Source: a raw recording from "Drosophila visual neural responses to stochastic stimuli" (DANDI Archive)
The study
The authors alter ion channel expression in single cell types of the fly motion-detection circuit and ask how the timing of excitatory and inhibitory inputs relates to the speed tuning of motion detection. Mi4 neurons are inhibitory medulla inputs to T4, the direction-selective cells for light edges.

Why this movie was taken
It is one of many recordings made to measure visual responses of individual cell types, with and without manipulation. This is a living female control fly (Mi4_GC6f, no manipulation listed). Mi4 neurons in the optic lobe carry GCaMP6f, which brightens as calcium rises; two-photon excitation at 930 nm. One grayscale fluorescence panel. The session used visual stimuli, but what was shown during this clip, and when, is not stored. The clip is a 59.69 s excerpt (raw frames 1897-2676 of 10105), 4 raw frames averaged per movie frame, about 0.31 s apart, assuming the stated 13 Hz rate (a series header says 3 Hz, taken to be an error). Frames appear already motion-corrected, which can leave black margins and jumps. 1 px smoothing, fixed contrast, gamma 0.9, enlarged 2x; bleaching not corrected. Scale not recorded; the view may be rotated or mirrored. Horizontal stripes or uniform flicker are probably stray stimulus light.

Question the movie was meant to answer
Does Mi4 calcium fluorescence change over time in a control fly during a visual-stimulus session, and if so where and how fast?

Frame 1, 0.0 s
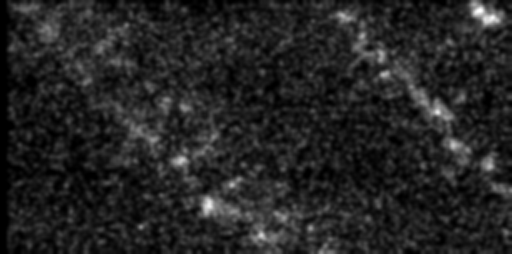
Mi4 neurons are columnar, GABA-releasing cells of the medulla, about one for each point the eye samples. In other work, each Mi4 arborizes in the distal medulla, where it receives input, and again in the proximal layers around M8–M10, where it contacts T4 dendrites. Mi4 depolarizes when its point in space brightens and responds fairly slowly. Its delayed, sustained inhibition of one side of the T4 dendrite is thought to help T4 reject motion in the null direction, so the timing of Mi4 activity should influence which speeds T4 prefers. This recording tests those dynamics in a control fly with no listed channel manipulation.

Here the Mi4 processes form two separated, beaded bands across a dark gap, one narrow and nearly continuous, the other broader and patchier. These are probably the two arbor layers, with the beads being terminals or varicosities of neighbouring columns, though the frame does not say which layer is distal. The brighter cluster beyond the narrow band could be a cell body or another piece of neurite.

GCaMP6f is dim and barely above noise in most processes, which fits low calcium. However, brightness also depends on expression and focus, so one frame cannot separate active terminals from well-labelled ones.

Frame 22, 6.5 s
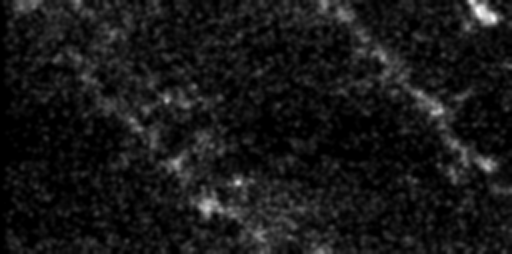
Mi4 calcium probably rises in the patchy band's brightest terminal cluster near the end of this interval, while the narrow band shows no shared rise. The terminal brightens by about 60% between roughly 4 and 5.5 s, holds for three or four frames, and is falling back by 6.5 s. The bead beside it nearly doubles over the same time. Haze around the terminal stays level or falls at the peak, so stray light does not explain the rise. The bright structure beyond the narrow band gains only about 10%, so a small focus shift can account for little of it. A local rise would fit Mi4 cells that each see a small patch of the visual field.

A group of beads farther along the patchy band also brightens, from about 2.5 s, and fades again by 6.5 s. Fine stripes of stray light run from about 0.6 to 5 s and then give way to broader, unsteady haze, so the stimulus may have changed just as these processes began to dim. The darker gap at 6.5 s probably reflects less stray light, not a fall in calcium.

A short process leaves the narrow band on the side away from the gap and reappears repeatedly, so it is probably a real neurite, perhaps one linking an arbor to its cell body.

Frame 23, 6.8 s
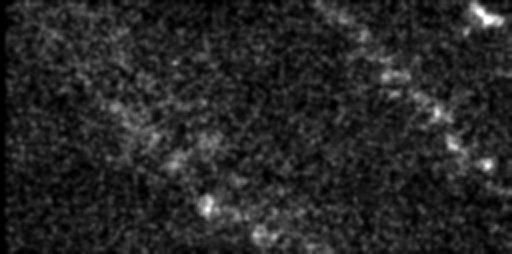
Mi4 calcium shows no clear change over this single 0.3 s step. The brightest terminal cluster of the patchy band looks brighter and more compact, while a small neighbouring bead fades and the narrow band breaks into separate varicosities. These opposite, local changes are no larger than the earlier frame-to-frame flicker. A brief rise confined to one column remains possible, but it would have to persist or recur at the same terminal to count as a response.

The haze has risen everywhere, including the gap with almost no labelled Mi4 processes, so it is probably stray stimulus light rather than calcium. If the screen did brighten, Mi4 cells viewing that region would be expected to depolarize, since in other work they respond to light increments with a slow, sustained rise. One frame may be too soon to see that, so the next second or so is a better test.

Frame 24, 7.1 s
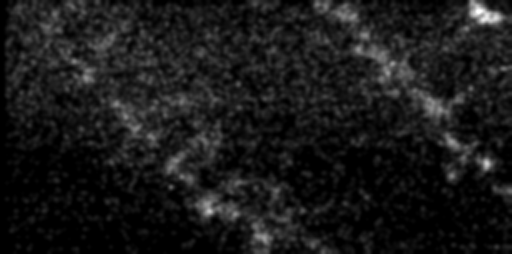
Mi4 calcium shows no rise in either arbor layer at this step. The patchy band's main terminal is dimmer than 0.3 s ago and well below its level at 5.8 s, so its calcium is probably still falling from that peak. The bead beside it stays low, after fading earlier with the terminal. GCaMP6f dims over a few tenths of a second or more, so a decline spread over about 1.3 s is an easy pace for the sensor.

The narrow band looks broader and more continuous, and fine processes appear between the patchy band's beads, but the total signal along the narrow band is unchanged. The haze has fallen sharply, and a darker background makes faint processes easier to see. The smoother outline therefore need not mean more calcium. If the brighter screen suggested at 6.8 s was real, no slow Mi4 rise has followed yet.

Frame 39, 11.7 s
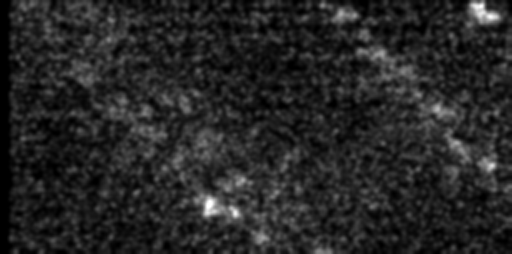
Mi4 calcium probably falls to a low and then rises again in the brightest terminal cluster of the patchy band. The terminal is dim from about 7.4 to 10.2 s, at about half its 5.5 s level, then climbs from 10.8 s and by 11.7 s is about 70% above that low. The bead beside it brightens with it. This is the same pair that rose at 5.5 s, so a recurring response in one or two columns is more plausible. If real, it would fit Mi4 cells that each see a small patch of the visual field.

The fine stripes of stray light were absent through the low and return at about 10.5 s, just before the climb, so the rise may follow a stimulus change.

The narrow band and the bright structure beyond it become slightly fainter by 11.1–11.7 s. The brain may have moved a little in depth, but a shift that dimmed those structures does not easily explain a gain of this size elsewhere. More distant parts of the patchy band stay dim, so any response is local so far.

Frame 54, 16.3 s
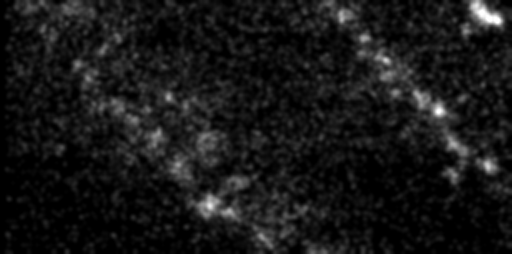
Mi4 calcium probably stays raised in the patchy band's main terminal for about 4 s, much as a sustained Mi4 response would. The terminal remains near 1.8 times its 8–10 s low from about 12.5 to 15.7 s, and the bead beside it also stays well above its earlier level. The fine stripes of stray light persist over most of this time, so the raised calcium accompanies one stimulus state. In other work Mi4 responses show little decay over time [PMC7069908]. The terminal keeps its position and outline, and the bright structure beyond the narrow band stays near its usual level, so focus is a weaker explanation than local calcium.

In the narrow band, one varicosity stands out at 13.2–13.5 s, weakens, and is bright again by 16.3 s. At 16.3 s varicosities brighten along much of that band, and the bright structure beyond it gains too, while the patchy band's main terminal starts to dim. Better focus on that side could produce this shared gain, although it cannot be told from a small calcium rise. The stripes have just given way to unsteady haze, so the terminal's dimming may follow a stimulus change.

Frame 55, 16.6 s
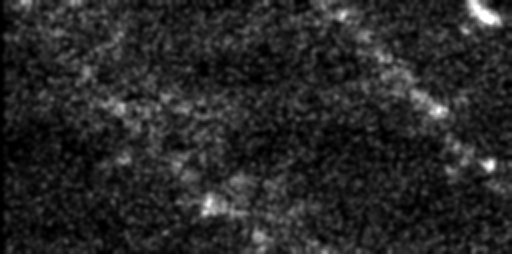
Mi4 calcium may be raised in one narrow-band column, but neither layer changes convincingly over this 0.3 s step. The varicosity that recovered at 16.3 s stays about 40% above its usual level, and the compact bead near the band's end is also bright. A small calcium rise in these columns is possible. However, the bright structure beyond the band is about a fifth above its usual level in the same two frames, so a better focal plane on that side probably adds to the gain.

In the patchy band, the beads that stood out at 16.3 s sink into a grainy haze, while the main terminal keeps roughly its brightness. The haze also rises across the gap, in broad horizontal zones, so stray stimulus light probably accounts for much of the lost contrast.

The haze returned within one frame, so its loss at 16.3 s was brief and gives little support for a lasting dark stimulus. If the screen has brightened, a slow Mi4 rise could still follow.

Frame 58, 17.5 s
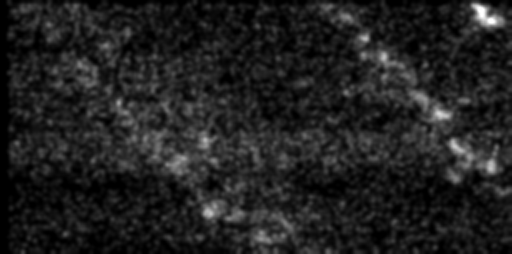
Mi4 calcium is probably falling in the patchy band's main terminal, which loses about a third of its signal in 0.9 s. It dims step by step through 16.9, 17.2 and 17.5 s, and the bead beside it weakens too. The decline follows the end of the fine stripes by a second or two, so the sustained rise during them may have ended with that stimulus state. GCaMP6f can decay this fast once calcium entry stops. No shared rise follows the 16.6 s brightening. Beads farther along the patchy band stand out at 17.5 s, but they lie in a zone of haze that also crosses the gap.

In the narrow band, the varicosity that was bright at 16.6 s has lost only part of its gain. A neighbour beside the end bead looks stronger at 17.2 s, but its gain above the haze is gone by 17.5 s, so that is better read as noise. The bright structure beyond the band is also easing back toward its usual level, so a relaxing focal plane could explain part of the narrow band's decline.

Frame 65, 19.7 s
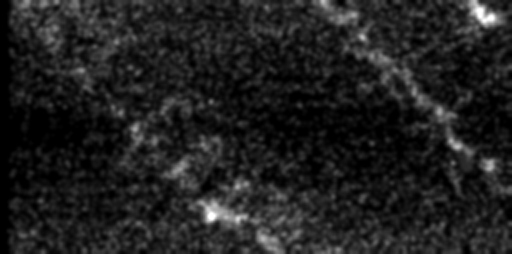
Mi4 calcium may be rising again in the patchy band's main terminal by the end of this interval, while the narrow band shows no shared rise. The terminal fluctuates from frame to frame through 17.8–19.1 s, largely as the few photons would allow, then is bright in both 19.4 and 19.7 s. The bead beside it climbs more steadily and nearly doubles between 18.5 and 19.7 s, which makes a real local change more likely. The haze is low by then, so stray light does not explain the gain. The narrow band and the bright structure beyond it do not brighten with the pair, so a shared improvement in focus does not explain it either, although a small tilt could.

The stripes are absent throughout, so a rise here would not be tied to them. It could be spontaneous, or driven by the unsteady light that produces the haze.

By 19.7 s the narrow band is a thin, continuous strand with a fine side branch near its end, probably revealed by lower haze rather than by calcium.

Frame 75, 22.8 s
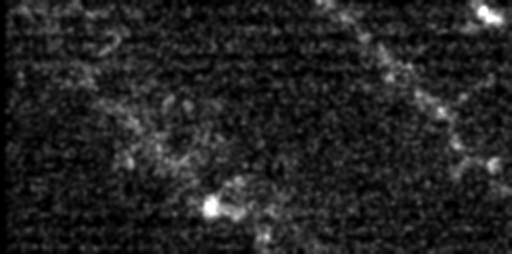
Mi4 calcium probably rises in several neighbouring processes of the patchy band, not only in the main terminal. The terminal is bright at 20.0–20.3 s, settles to an intermediate level by 21.5–22.2 s, then by 22.8 s reaches its highest level so far, about half again above that. The bead beside it gains by a similar proportion. A group of beads farther along the band also strengthens from about 22.5 s, so more than one column may be active.

The fine stripes returned at about 20.6 s, so the peak falls about 2 s into the third period of stripes. The terminal was also raised during parts of the first two. Haze around it stays steady, so stray light does not explain the gain. The repeated pairing makes a stimulus-related Mi4 response more plausible, though the earlier rise without stripes shows the link is not exclusive.

The bright structure beyond the narrow band dips at 21.8 s and recovers by 22.8 s, so a small focus shift may contribute. The narrow band as a whole does not rise with the patchy band. The fork near its end reappears in several frames and is probably a real neurite.

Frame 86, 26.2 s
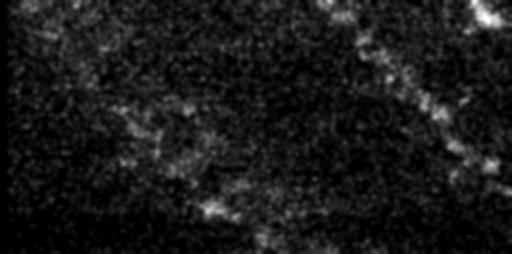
Mi4 calcium in the patchy band's main terminal probably stays high for about a second and then falls quickly. The terminal is still bright at 23.4 s, loses more than half its signal by 24.0 s, stays low through 24.6 s and recovers only partly by 25.8 s. The bead beside it falls with it. GCaMP6f can decay within 0.6 s, so the end of a short transient in one or two columns fits the speed of the fall.

The 24.0 s frame also softens the narrow band and the bright structure beyond it, but by only about 15–25% from 23.4 s. A focus shift can therefore account for part of the drop, not clearly for all of it, and the terminal stays low for two more frames.

Beads farther along the patchy band remain strong until about 25 s, while the fine stripes are still present. Calcium there may outlast that in the main terminal, as expected if separate columns see different parts of the stimulus. A short oblique process reappears at 23.4, 24.6 and 25.5 s, so it is probably a stable neurite. Neither arbor layer rises as a whole.

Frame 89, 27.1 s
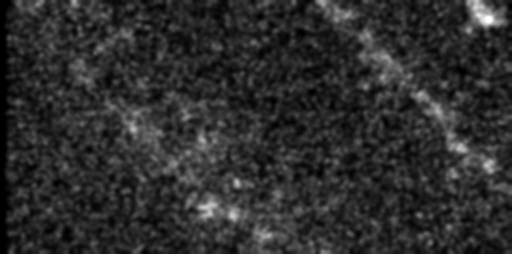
Mi4 calcium shows no sustained or shared rise over this 0.9 s. In the patchy band, the main terminal and the bead beside it stay lit at 26.5 s, fade sharply together at 26.8 s and are back by 27.1 s. Stray light cannot explain the fade, because haze around that terminal is higher at 26.8 s than at 26.2 s. Such a quick dip and recovery fits poorly with Mi4's slow response and is fast for GCaMP6f decay, so these neighbouring processes more likely left focus briefly and returned. The narrow band keeps its varicosities at 26.8 s but dims by about 15%, so a focus change would have been uneven across the two layers. The 24.0 s drop was different: the terminal then stayed low for about three frames, so this one-frame dip says little against a calcium fall there.

By 27.1 s a compact bead nearer the gap also stands out, but haze has risen across the gap too, which probably inflates its apparent gain. If that haze marks a brighter screen, a slow Mi4 rise could still follow.

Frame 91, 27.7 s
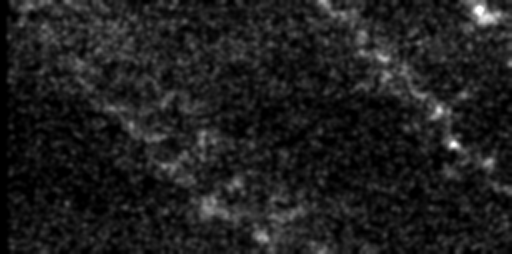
Mi4 calcium may have risen in one or two columns of the narrow band, but the two arbor layers still show no shared rise. Two neighbouring varicosities near that band's end become compact and much brighter between 27.4 and 27.7 s, while the end bead beyond them dims. The haze is falling over this period, so stray light cannot explain the gain, and GCaMP6f can rise within 0.3 s.

Focus remains a strong alternative. The varicosities narrow as they brighten, the structure beyond the band also tightens to a point, and fine branches of the patchy band become easier to trace, helped by the darker background. Meanwhile the patchy band's main terminal softens and the bead beside it nearly disappears, which an uneven shift in depth could produce. Persistence at the two varicosities would favour a Mi4 response.

The haze at 27.1 s largely cleared within 0.6 s, so it gives little support for a lasting brighter screen.

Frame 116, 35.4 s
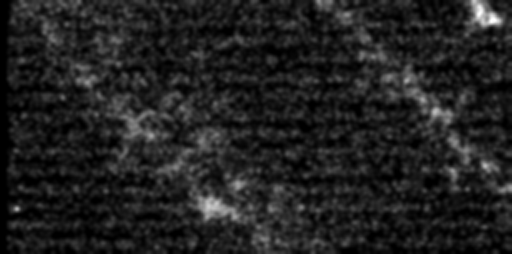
Mi4 calcium probably rises again in the patchy band's main terminal late in this interval, while the narrow band stays near its usual level. The terminal is moderately bright at 28.9–29.5 s, falls to a low at about 30.8 s, and after a partial gain is dim again at 33.2–33.8 s. It then brightens by about half at 34.5 s and holds through 35.4 s. The bead nearer the gap strengthens with it, and beads farther along the band peak modestly around 33.5 s. The bright structure beyond the narrow band is somewhat dimmer at 34.5–35.4 s than before, so a general improvement in focus does not explain the terminal's rise.

The fine stripes, back since about 30.5 s and clear by 32.9 s, are not a new kind of stimulus light. They have now come four times, for about 5 s each, with about 5 s of unsteady haze between them, so the stimulus probably alternates between two states every 5 s. The terminal's late rise recalls its peak near the end of the first stripe period. That would suit a slow Mi4 response, though four periods with varied timing are not yet firm proof.

The two narrow-band varicosities that brightened at 27.7 s do not remain bright, so they do not support a sustained response there.

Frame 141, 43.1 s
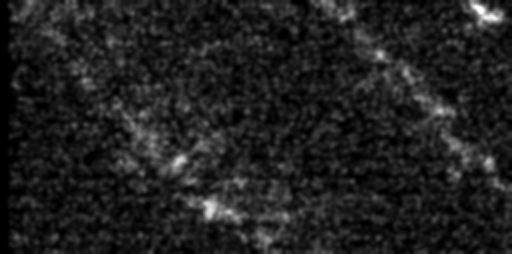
Mi4 calcium probably falls and recovers in step with the stimulus in several parts of the patchy band. The main terminal is still bright at 36.0 s, shortly after the stripes give way to haze, then declines over about 2 s to roughly half that level at 38.2–39.4 s. After the stripes return at about 40.6 s it regains brightness, and by 43.1 s it is nearly back. The bead beside it follows a similar course. Beads farther along the band are also dim in the haze and roughly twice as bright by 41.2–41.8 s, so more than one column probably takes part.

A fall and recovery over seconds suits Mi4's slow signals better than frame-to-frame flicker. Focus is a weaker explanation: at the terminal's low, the narrow band and the bright structure beyond it are at or above their usual level, and the terminal keeps its position. An uneven tilt remains possible.

At 43.1 s a bead on the short oblique process becomes compact and bright without a rise in haze. A one-column calcium rise is possible, but a single frame is too little to decide. The narrow band shows no matching change, so the response, if real, does not involve both layers equally.

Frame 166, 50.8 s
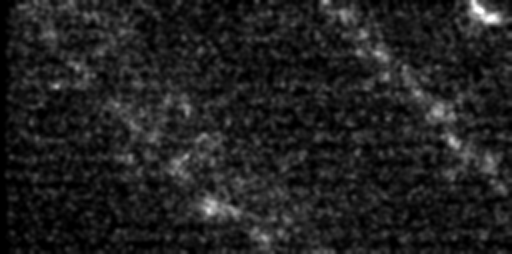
Mi4 calcium probably rises briefly in several neighbouring columns of the patchy band. A row of beads beyond the short oblique process brightens strongly at 44.3–44.6 s, to roughly 1.5–2 times its level half a second before. It then weakens over about 2 s and is faint by 48–50 s. The gain follows the beads and not the gap, so the faint stripes of stray light cannot account for it. The peak comes about 4 s into a stripe period, and the fade continues through the haze that follows. The narrow band's end bead brightens in the same two frames, so a depth shift may add to the peak, but the seconds-long decline is compatible with Mi4's slow signals and with GCaMP6f.

The main terminal, moderately bright through 46.8 s, also drops by about a third to a low at 48.0–49.2 s, while the stripes are absent. It begins to recover at 50.5–50.8 s, as the stripes return, but one or two frames cannot show whether this is a response.

The narrow band remains traceable throughout, with no sustained shared rise. Calcium change is therefore concentrated in parts of the patchy band, and different beads there peak at different times.

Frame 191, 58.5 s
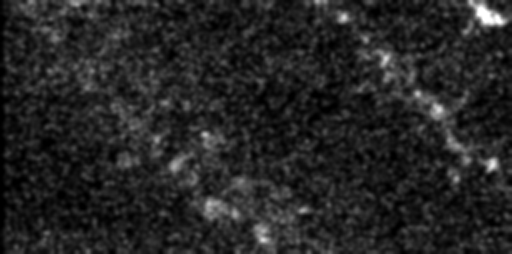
Mi4 calcium probably rises strongly in at least three terminals of the patchy band, the clearest multi-terminal event of the clip. The main terminal stays at a moderate level until about 53.5 s, nearly doubles by 55.4–55.7 s, and is back near its starting level by 57.2 s. The bead beside it and the bead farther along the band each more than double over the same 2 s. The far bead declines more slowly and is still raised at 57.2–58.5 s, as different columns or different calcium clearance would allow. The rise comes late in a stripe period, and the fall begins as the stripes give way to haze.

The haze around the terminal is level or low at the peak, so stray light does not explain it. The bright structure beyond the narrow band gains less than a tenth and the narrow band hardly changes, so a general focus shift is unlikely. The terminal brightens without becoming clearly narrower, which also favours calcium over sharper focus. A local tilt cannot be excluded.

By 58.5 s a short curved process and the narrow band's end bead stand out, and the frame margin has shifted, so movement may contribute to those smaller changes.

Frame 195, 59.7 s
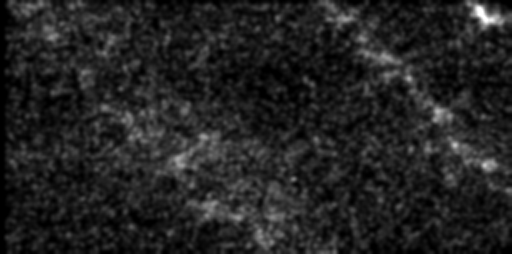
Mi4 calcium is probably still falling in the patchy band as the clip ends. The main terminal loses about a third of its signal from 58.8 to 59.7 s, and the bead farther along fades by 59.4 s. The stripes are absent. Several small beads that were sharp at 58.8 s blur by 59.1 s, so depth may have shifted a little too. The narrow band ends near its usual level, with its end bead still lit.

Over the minute, the patchy band shows a repeating pattern. In all six stripe periods the main terminal was brighter late in the stripes than late in the haze that followed, by about 40% on average. A group of beads farther along was nearly twice as bright. The narrow band and the bright structure beyond it changed by about 1–2%, which argues against stray light and general focus. A slow, stimulus-linked Mi4 response in a few columns is the best reading, with caution: six cycles are few, rise times varied, and some rises came outside the stripes. Averaging each column over many repeats with known stimulus timing would settle it.

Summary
Mi4 neurons are columnar, GABA-releasing medulla cells. In other work, their slow, low-pass response acts on the null side of the T4 dendrite and helps T4 reject null-direction motion [PMC7069908]. Here Mi4 processes form a narrow, nearly continuous band and a broader, patchy one, probably two arbor layers.

Stray light alternates every 5 s or so between fine, steady stripes and broad, unsteady haze, so the stimulus probably has two states in a cycle of about 10 s. Average stray light is nearly the same in both. Parts of the patchy band follow this cycle. The main terminal peaks at about 5.5, 14, 23, 35–36 and 55.5 s, usually in or just after a stripe period, and falls toward half its peak in the haze. Its most reliable lows are at 8–10, 38–39 and 48–50 s. A group of beads farther along rises with the stripes too, most strongly at 44.3–44.6 s. At 54–56 s three terminals roughly double together. The narrow band and the bright structure beyond it do not follow the cycle. One narrow-band varicosity brightened by about 40% at 16–17 s, but the bright structure gained at the same time, so focus probably contributed.

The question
Yes: fluorescence changes over time, mainly in the patchy band's main terminal, the bead beside it and a bead group farther along. In all six cycles the main terminal was brighter late in the stripes than late in the following haze, by about 40% on average; the bead group was nearly twice as bright. Rises take about 1–3 s and falls about 1–3 s, compatible with GCaMP6f and with slow Mi4 signals. Haze was subtracted in this comparison. The bright structure and the narrow band changed by only 1–2% and the terminal kept its position and width, so local calcium is more likely than stray light or focus. A local tilt cannot be excluded, timing varies between cycles, and some rises (19–20 s) fall outside the stripes. A clip from another control fly, with a similar cycle, shows a much stronger Mi4 rise in each stripe period across many columns; a third fly was mixed. Stimulus content is unknown, so what drives the rise cannot be said.

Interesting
1. The patchy band follows the stimulus cycle while the narrow band does not. Calcium could be regulated separately in input and output arbors, or the active columns may be in focus in only one layer. I am moderately confident of the difference in this clip but not of its cause: in another clip from this fly, parts of both bands rose with the stripes. Imaging volumes with a calcium-insensitive red marker would separate these.

2. Calcium rises during the steadier stripes and falls in the unsteady haze, although average stray light hardly differs. Mi4 may be held down by rapid flicker, or the two states may differ in pattern in a way stray light does not show. This is a guess. Recording with steady and flickering screens of equal mean light would test it.

3. Averaged over the minute, thin neurites cross the gap from one band to the other, and others leave the narrow band on its far side, toward the bright structure. The first are probably Mi4 axons linking two arbors of the same cells. The second may be cell-body fibres, which would make the narrow band distal and the bright structure a cell body or thick neurite. I am confident that the neurites are real, less so of these identities. Single-cell labelling would test this.

